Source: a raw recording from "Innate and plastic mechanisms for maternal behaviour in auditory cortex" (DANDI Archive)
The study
Virgin female mice can learn to retrieve isolated, crying pups while co-housed with a mother and litter. The authors imaged calcium in excitatory or inhibitory auditory cortex neurons of female mice while playing pure tones, pup calls, or calls morphed to be faster or slower, to ask how much of the sensitivity to pup calls is innate and how experience and oxytocin shape it.

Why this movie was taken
It is one of many recordings made to compare responses to call tempo between animals with different pup experience; it was not chosen for what it shows. It shows the right auditory cortex in vivo of mouse EV86 (C57BL/6), a pup-experienced, co-housed virgin. Two-photon imaging of a calcium indicator (type not recorded) in excitatory neurons; a cell brightens as calcium rises with firing. One grey panel. Pup calls with changed inter-syllable intervals were played, but sound times are not stored, so no change can be tied to a particular sound. Clip 0 to 58.62 s, 230 frames, about 0.26 s apart, from raw frames 423-656 of 2020. Running mean of 5 frames (1.3 s), which blurs fast events; light smoothing; fixed contrast; no motion or bleaching correction, so tissue movement or focus shifts can mimic signal changes. Fine flicker is photon noise. Scale not recorded; the picture may be rotated or mirrored.

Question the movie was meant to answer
Do excitatory neurons in this field change in brightness during playback of tempo-morphed calls, and if so which cells, when and for how long?

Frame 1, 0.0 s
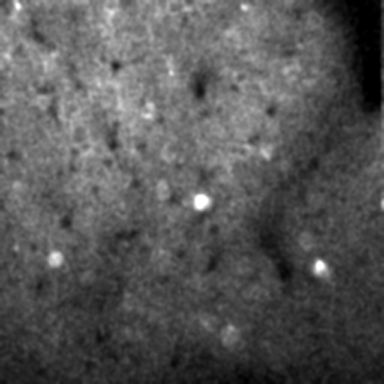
The excitatory neurons of this mouse's right auditory cortex sit in a felt of dendrites and axons, and both carry the calcium indicator. When a neuron spikes, voltage-gated channels let calcium into its soma, and the indicator brightens within a fraction of a second and dims more slowly as calcium is cleared. In such cortex, excitatory cells usually fire sparsely, held in check by local inhibition, so a call should engage only a few of them. The experiment asks whether, in a virgin that has lived with mother and pups, these neurons respond to calls whose syllable rhythm has been altered.

Now most somata are near resting calcium: they show as faint rings around darker nuclei, barely above the neuropil, which suits an indicator kept out of the nucleus. Three compact cells are far brighter and filled through the nucleus. They may be firing strongly, but steady overexpression or poor health is as likely, and only a change over time can separate these. A paired bright spot in the upper neuropil may be part of a soma or processes. Unlabelled dark spots and a broad dark band are probably blood vessels, which shadow the tissue beneath and give fixed landmarks for judging movement.

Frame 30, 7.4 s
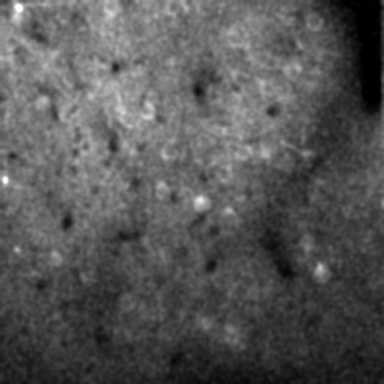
The three compact neurons are discharging in separate episodes and then letting calcium fall, so their brightness was largely activity and the earlier suggestion of steady overexpression or poor health is now less likely. The central and left cells dip until about 3 s, peak again at 4.4–4.9 s and then fade; the right cell stays bright through the dip and dims only after about 4.5 s. By 7.4 s the left cell is almost at neuropil level. These falls over one to three seconds suit pumps and buffers clearing calcium once spiking stops.

Beside the broad vessel, a short elongated process flares at 1–2.5 s, probably a dendrite. Beyond the left cell, a small filled cell or process flares at 2.3–4.6 s, peaking near 3.3 s, just before its neighbour. Another small spot has lit at the left edge by 7.4 s.

The whole tissue slides sideways by about a third of a soma width until 2 s and mostly returns by 5 s. The shared dip and the early process may therefore owe something to a changed plane, whereas the falls after 5 s come while the tissue moves less. Whether calls drove any of it is unknown.

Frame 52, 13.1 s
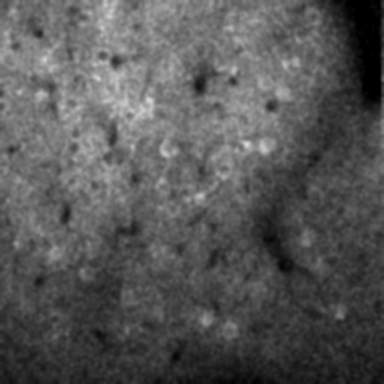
The left neuron fires again while the other two compact cells quiet down. From near neuropil level it fills with calcium by 8.2 s, peaks at 8.9 s, falls by 10 s, partly recovers near 11 s and is faint by 12.3 s, probably a burst followed by weaker firing. The right cell continues, without a step, the steady decline it began near 5 s, so its dimming as the left one brightens looks like clearance after its own burst, not an opposition between the two. The central cell fades over about five seconds, slower than its earlier falls, so its spiking may taper, or it may be leaving the plane.

The two small bright spots, at the upper corner and the left edge, vanish within about a second, probably because brief calcium events ended or processes left the plane.

Between about 11.3 and 13.1 s the vessels shift together by about a third of a soma width, some dark profiles and a fine process newly appear, and one sharp ring blurs. The paired cells that now brighten near the broad vessel band may therefore just be better focused; sustained firing is unproven.

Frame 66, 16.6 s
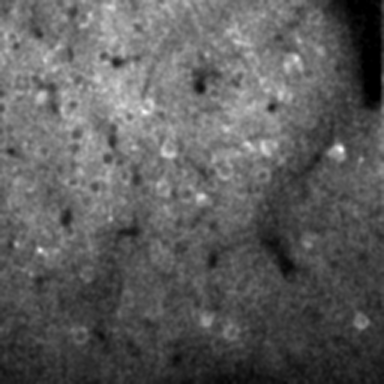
Part of the population may be firing here, but the plane has just moved through tissue, so only a few changes can be read as activity. The best candidate lies where the central compact neuron faded earlier: a small, filled soma, probably that same neuron cut nearer its edge, brightens from 14.1 s, peaks near 15.1 s and falls by 16.4 s, while rings around it keep sharpening. That rise and fall suits a short burst followed by calcium clearance, weaker than its first ones.

Across the vessel, a soma barely visible at 13.6 s is bright by 14.3 s and stays bright to 16.6 s; it could be sustained firing or a cell entering focus. The paired spots near the upper vessel edge brighten to 15.4–16.1 s as they resolve into an arched soma. A ring-shaped neuron near the far lower edge, invisible at 15.6 s, appears by 16.1 s and is still brightening at 16.6 s, too recently to interpret.

The pair flagged earlier near the band loses its filled look and turns ring-like, favouring focus over firing. Elsewhere, one lower cell disappears, new rings appear, and several small dark vessel profiles fade, which confirms a depth shift.

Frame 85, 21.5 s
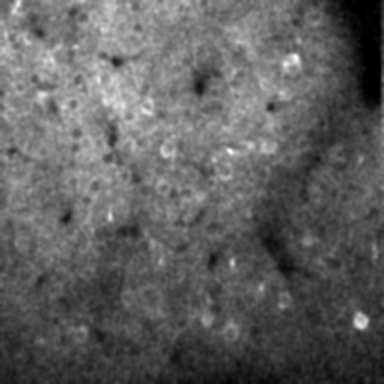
A ring-shaped neuron near the left edge gives the clearest calcium transient of this stretch. It is inconspicuous at 17.4 s, bright by 18.2 s, strongest near 18.7 s, mostly faded by 20.0 s and nearly back in the neuropil by 20.7 s. The compact soma and vessels beside it hold their form, so a brief burst followed by calcium clearance fits better than focus. A process in the near corner lights over the same period but outlasts it; shared drive is possible but unproven.

The soma across the broad vessel dims over about two seconds yet leaves a faint ring, so its earlier brightness was probably firing. The arched upper soma brightens by 18.2–18.9 s and stays bright, suggesting prolonged firing or better focus.

The far lower neuron brightens modestly to 17.2 s, dims to a trace by 20.5 s, then fills sharply by 21.5 s, suggesting a fresh burst. At that moment the neuropil across the field gains a few per cent and several thin, parallel streaks light up, while vessels and rings stay almost still. Lateral movement is therefore a poor explanation; the streaks are more likely dendrites cut obliquely and sharing a population event, although a brief depth wobble remains possible.

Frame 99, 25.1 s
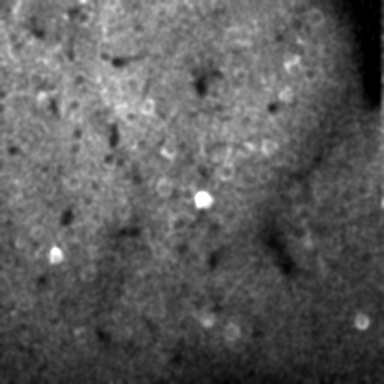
The central and left compact neurons, the two that were bright at the start and peaked together near 4–5 s, begin strong bursts together again. Neither stands out at 23.8 s; both are filling by 24.3 s and very bright by 24.6 s, and the central one is fuller still at 25.1 s. Nearby vessels and most rings keep their form, so calcium entry from spiking explains the jump better than focus. The averaging hides which led, and the central cell is too bright for its true peak to be seen. A repeated joint onset makes shared input more likely than chance, though a sound cannot be named as its source. Most neighbours stay quiet: in awake rat auditory cortex, too, fewer than 5% of neurons respond strongly to a sound at any instant (PMC2214813).

The far lower neuron fades from its peak near 22 s to a ring by 25.1 s. That decay supports the burst proposed earlier, with calcium clearing while the soma remains in plane. A lower-left ring brightens faintly with it, near 22.3 s, and fades by 23.3 s.

The small streaks and the broad neuropil signal also fade by about 23 s. Because they decline alongside the far lower neuron, calcium clearing after a shared event fits them. The arched upper soma weakens and breaks up, so its earlier prolonged brightness still cannot be assigned to firing.

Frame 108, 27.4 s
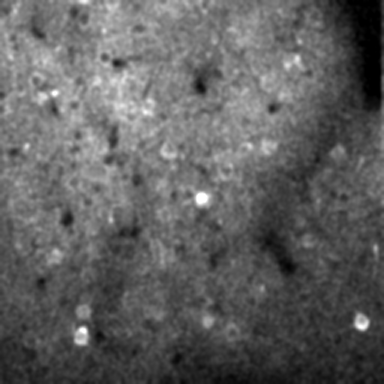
The two neurons that lit together now part ways, so any shared drive did not produce equal responses. The left cell declines from about 25.3 s and falls almost to neuropil level by 27.4 s, as expected when spiking stops and calcium is cleared. The central cell stays very bright, shrinking only from about 26.6 s, so it probably fired longer or took in more calcium, although its core is too bright for early decline to show.

Activity spreads to other cells in what looks like a second population event. From about 26 s the far lower neuron refills, the neuropil again gains a few per cent, and thin streaks light at the same sites as near 21.8 s, while vessels barely move. The lower-left ring that brightened faintly then also rises, from a faint outline at 26.1 s to a bright soma by 27.1 s, and a paler neighbour follows. Recurrence at fixed sites favours calcium in the same cells and dendrites over lateral movement, though repeated depth wobble could mimic part of it.

The soma across the broad vessel that was bright near 16 s brightens again, peaks near 26.4 s and dims, a transient-like course. The lower-left pair still needs its decay to confirm firing.

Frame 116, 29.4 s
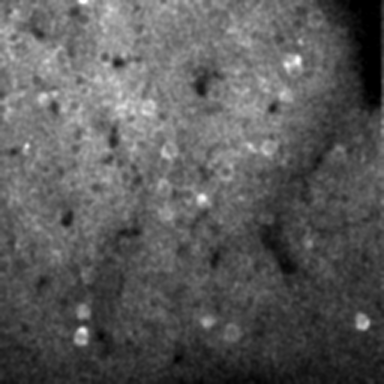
The lower-left pair now looks like two neurons that really fired, because both show calcium falling after the rise that needed confirming. The paler cell keeps filling until 28.2–28.4 s and has lost about half its brightness by 29.4 s, a short transient. Its brighter partner, which rose about a second earlier, holds until about 28.4 s and has lost less by 29.4 s, so it probably took in more calcium or kept spiking. Their close timing permits shared input but does not prove it.

The central neuron dims steadily yet remains filled, as expected if its long burst has ended and calcium is being cleared. The far lower neuron also declines, supporting its second burst, and the broad neuropil signal begins to fall with it after about 28.2 s. A small spot at the left edge brightens through 28.2–28.7 s and fades, perhaps a process.

The arched upper soma brightens again by 29.2 s, but rings nearby sharpen and fine mid-field processes disappear over the same period. A depth shift could therefore explain its return and some of the dimming elsewhere.

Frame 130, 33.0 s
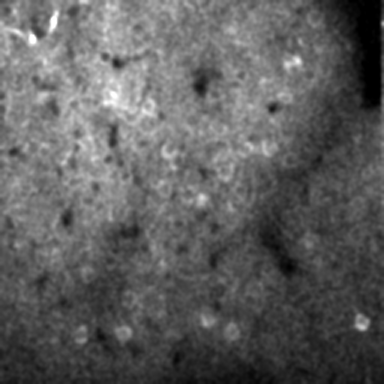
A branched process in the near upper corner, probably a dendrite, now carries the strongest signal in the field. It is barely visible at 31.2 s, bright at two swellings by 31.7 s, and visible along two arms by 33.0 s. Spikes in a soma outside the plane, or a local dendritic spike, could load it with calcium; movement into focus is also possible. Nearby neuropil brightens too, with a compact spot growing from 32.5 s, which might reflect shared input.

The lower-left pair falls close to background by 30.7 s, which supports the transients proposed earlier. The far lower neuron dims until about 31.7 s and refills by 33.0 s, perhaps a third burst. A small cell beside the fading central neuron flares near 31.2 s and subsides by 32.5 s, probably briefly active.

A new lower soma appears at 32.5 s, but rings break into crescents and the lower-left vessel shadow fades by 33.0 s. A depth shift therefore weakens these latest gains as evidence of firing.

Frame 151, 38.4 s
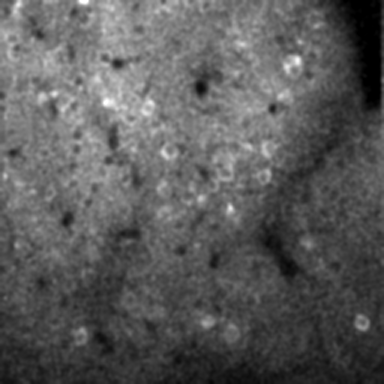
The brighter of the two lower-left neurons fires what is probably another strong burst. Its faint ring at 33.0 s fills by 33.8 s, peaks near 35.3 s and sinks back to a ring by 38.4 s, while its steady outline and the vessel profiles beside it argue for calcium entry and clearance rather than focus. The far lower neuron fills at nearly the same moment, peaks near 33.8 s and dims from about 34.3 s, and the neuropil brightens with both, so the pair again joins a wider event. A soma next to the lower-left neuron vanishes by 33.8 s and takes no part.

Activity then appears elsewhere: the small mid-field cell that flared near 31.2 s lights again at 35.8 s, peaks near 36.8 s and fades by 38.4 s. A left-edge spot that also lit near 31.2 s peaks just before it, at 36.3 s. A repeated pairing makes shared input more plausible, but it remains unproven.

The branched dendrite is gone by 34.8 s, by calcium clearance or movement out of plane. The upper-left compact spot dips then and rebrightens by 35.8 s, perhaps a second event. Several rings, including the arched soma, close into complete outlines by 38.4 s, favouring a depth shift over firing there.

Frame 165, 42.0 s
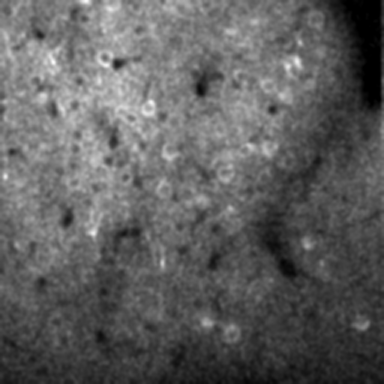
The clearest probable discharge is a short burst in a ring-shaped neuron on the near side of the broad vessel. It brightens abruptly between 38.1 and 38.9 s, is still bright at 39.7 s and returns toward a plain ring by 40.2–40.7 s, while neighbouring rings keep their form. The upper-left compact spot fades over the same second or so, consistent with calcium clearance after its proposed second event.

Later changes mix a possible population event with a depth shift. The lower-left neuron that burst earlier is lost by 39.7 s, the far lower neuron shrinks from a ring to a crescent, and a ring appears beside an upper-left vessel from about 40.7 s, as expected if the plane moves. Yet from 41 s the neuropil brightens across the field by several per cent, and two tapering, forked structures, probably dendrites, light together and are already weakening by 42.0 s. One lies where a streak lit near 26.7 and 33.7 s, so calcium entry is as plausible as entry into the plane. A ring-shaped soma across the broad vessel, beside the place of the early right cell, brightens gradually from about 40.2 s, too slowly to distinguish firing from better focus.

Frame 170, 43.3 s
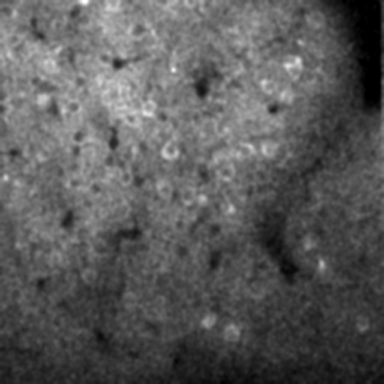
A weak return of the early right compact neuron is the best candidate for activity here. At its old place across the broad vessel a small elongated bright spot grows from 42.0 s, peaks near 43.0–43.3 s and is still bright at the end, while the ring-shaped soma beside it dims. Modest calcium entry in a cell now only grazed by the plane would look like this, but so would a change of depth. The small mid-field cell and the left-edge spot, which lit together near 31 and 36 s, also brighten again at about 42.5–43 s, more faintly than near 36 s; the repeat keeps shared input plausible.

The two forked dendrites fade together by 42.5–42.7 s as the broad neuropil signal falls, and the ring-shaped soma beside the upper-left vessel is lost soon after. Calcium clearing after a brief event fits the dendrites and neuropil; a short displacement of the plane fits the ring. The far lower neuron falls from a crescent to a faint ring, and a mid-field crescent closes into a full ring, again favouring changing depth. A tiny spot lights up near an upper vessel from 43.0 s, too recently to interpret.

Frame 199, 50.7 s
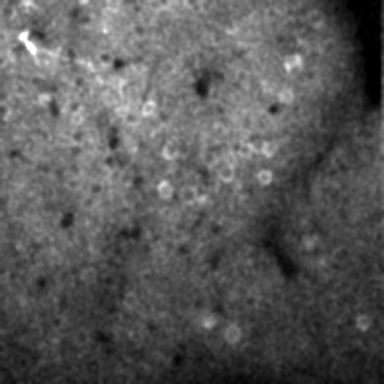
Three sites take on calcium between 48.1 and 50.4 s: two mid-field neurons and a process in the near upper corner. The more central neuron, already a faint ring, leads; it fills from 48.1 s with a thin process attached, peaks near 49.4 s and is a fading ring at 50.7 s, while nearby rings and vessels hold their form, so a short burst followed by calcium clearance is likely. Half a second later the ring-shaped neuron beside the broad vessel, the one that burst near 38.9 s, brightens even more strongly, peaks near 49.9 s and declines; a second burst is likely. The corner process, clearly a branched dendrite, peaks near 50.4 s, with a long thin branch that is already dimming at 50.7 s. Its arms do not match those seen near 33 s, so it may be a different segment or cell. Shared input is possible, but unproven.

Earlier, the far lower and lower-left neurons brighten together from about 45 s, both peak near 46.6 s and both fade by about 48.1 s, as the neuropil rises and falls modestly. This repeats their earlier joint episodes, and the steadier pair between them favours firing over a depth shift.

The elongated spot across the vessel and the tiny upper spot were gone by about 44.5 s, so neither shows sustained activity.

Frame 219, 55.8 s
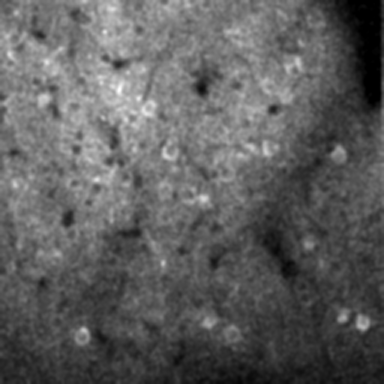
The far lower neuron fires what is probably another burst, and its neighbour then fires one of its own. The far neuron fills between 50.7 and 51.5 s, peaks near 52.2 s and is a faint ring by 55.0 s. The neighbour, unseen at 53.2 s, appears by 54.0 s, peaks near 54.8 s and is fading by 55.8 s as the far neuron refills. This alternation resembles staggered drive to adjacent cells, but two cells at different depths could trade places in focus. The steadier pair nearby argues against a large shift.

The central and left compact neurons, quiet since about 30 s, brighten together once more, weakly, from about 54.4 s and peak near 55.3 s. This third joint rise supports shared input to the two, whatever its source.

The mid-field neuron that burst near 49.4 s keeps dimming and is only a faint outline by 52.5 s, consistent with clearance, while its partner by the vessel disappears entirely, so loss of focus may contribute. The corner dendrite shrinks by 51.5 s and vanishes by 52.5 s, ending its strong signal.

The soma across the broad vessel seen near 16 and 26 s reappears by 51.5 s and persists, which suits entry into focus as well as sustained firing. The lower-left neuron appears sharply at 55.8 s; its decay must show whether this is a burst.

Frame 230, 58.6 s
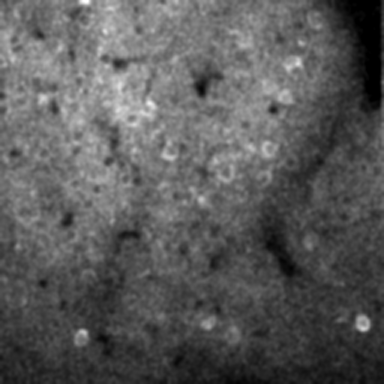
The lower-left neuron completes what is probably a burst: its sharp ring brightens by 56.3–56.8 s, then dims gradually to a paler soma by 58.6 s. Its outline stays in place, so this is the decay that was needed, and calcium clearance fits. The far lower neuron refills in the same half second and keeps most of its brightness to the end, suggesting continued firing. The neuropil brightens across the field with them, peaking near 56.3 s, and thin streaks return, so the two neurons again join a wider event. The far neuron's neighbour fades by about 57.3 s.

The soma across the broad vessel dims from 56.8 s and is lost by 58.1 s. Over the same period fine mid-field processes vanish and several rings emerge near the vessel, so a depth shift may add to the fading. A small spot beside a left-edge vessel flares at 57.3–57.6 s and disappears, perhaps a process.

Overall, a few excitatory neurons here probably fire in sparse episodes lasting about one to several seconds. The episodes are not all independent: the far lower and lower-left neurons repeatedly rise together with the neuropil, and the central and left compact cells form another pair. Without sound times, none of this shows a response to calls or their tempo.

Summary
Excitatory neurons in the auditory cortex take in calcium when they spike; the indicator reports this as a fast brightening, then a slower dimming as calcium is pumped out and buffered. Most somata here stay as faint rings, consistent with sparse firing, while a few discharge in episodes. Three compact neurons are bright at 0 s. Two of them, central and left, peak together at 4.4–4.9 s, again from about 24.3 s and weakly near 55.3 s; the left one also refires alone near 8.9 s. A ring-shaped cell bursts at 18.2–18.9 s. The far lower neuron brightens repeatedly from about 16 s, and a lower-left neuron often rises with it (near 22, 27, 34, 46.5 and 56.5 s), while the neuropil brightens by several per cent across the field and thin streaks, probably dendrites, light at repeated sites. Two mid-field neurons burst at 48–50 s. Tissue movement, largest at 0–5 and 11–13 s, and depth shifts, notably near 13–16, 33 and 41–43 s, make many other changes ambiguous.

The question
Partly. A minority of excitatory neurons change brightness, for about one to several seconds. The best evidence comes from cells whose outlines or neighbouring landmarks hold steady: the ring-shaped neuron at 18.2–20.0 s, the central neuron from 24.3 to beyond 29.4 s with the left one to 27.4 s, a lower-left neuron at 26.1–30.7, 33.0–38.4 and 55.8–58.6 s, and the far lower neuron in repeated episodes (peaks near 22, 27, 34, 46.6, 52 and 56.6 s, faint at 43.3 s). Some cells are not independent: the last two co-vary with each other and with the neuropil, which in other cortex pools many axons and dendrites (PMC5519560). Whether calls or their tempo drove any of this is not answered at all, because sound times are missing. The averaging also hides exact onsets, and uncorrected motion leaves some cells undecided.

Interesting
1. The far lower neuron's episodes begin near 16, 21, 26, 32.5, 45, 51 and 55.5 s, mostly five to seven seconds apart with one longer gap, and most coincide with the lower-left neuron and a field-wide neuropil rise. This could reflect a repeated sound, an internal or arousal-linked rhythm, or movement that changes depth. Confidence in the shared recurrence is good, in regularity low. Aligning the full motion-corrected recording to stimulus times, and comparing it with silence, would test this.

2. The central and left neurons rise together three times, at 4–5, 24.3 and about 54.4 s, but stop at different times, and the left one fires alone near 8.9 s. They may share an input but differ in inhibition, intrinsic excitability or calcium handling. Confidence in the different decays is good, in shared input moderate. Many repeated trials, or paired recordings, could distinguish these.

3. A branched process, probably a dendrite, brightens at 31.7–33.0 s, and another or a different segment of it at 49–51 s, with no visible parent soma. They could carry back-propagating or local dendritic spikes, or simply enter focus. Confidence is low. Fast volumetric imaging with a calcium-insensitive structural marker would separate these.

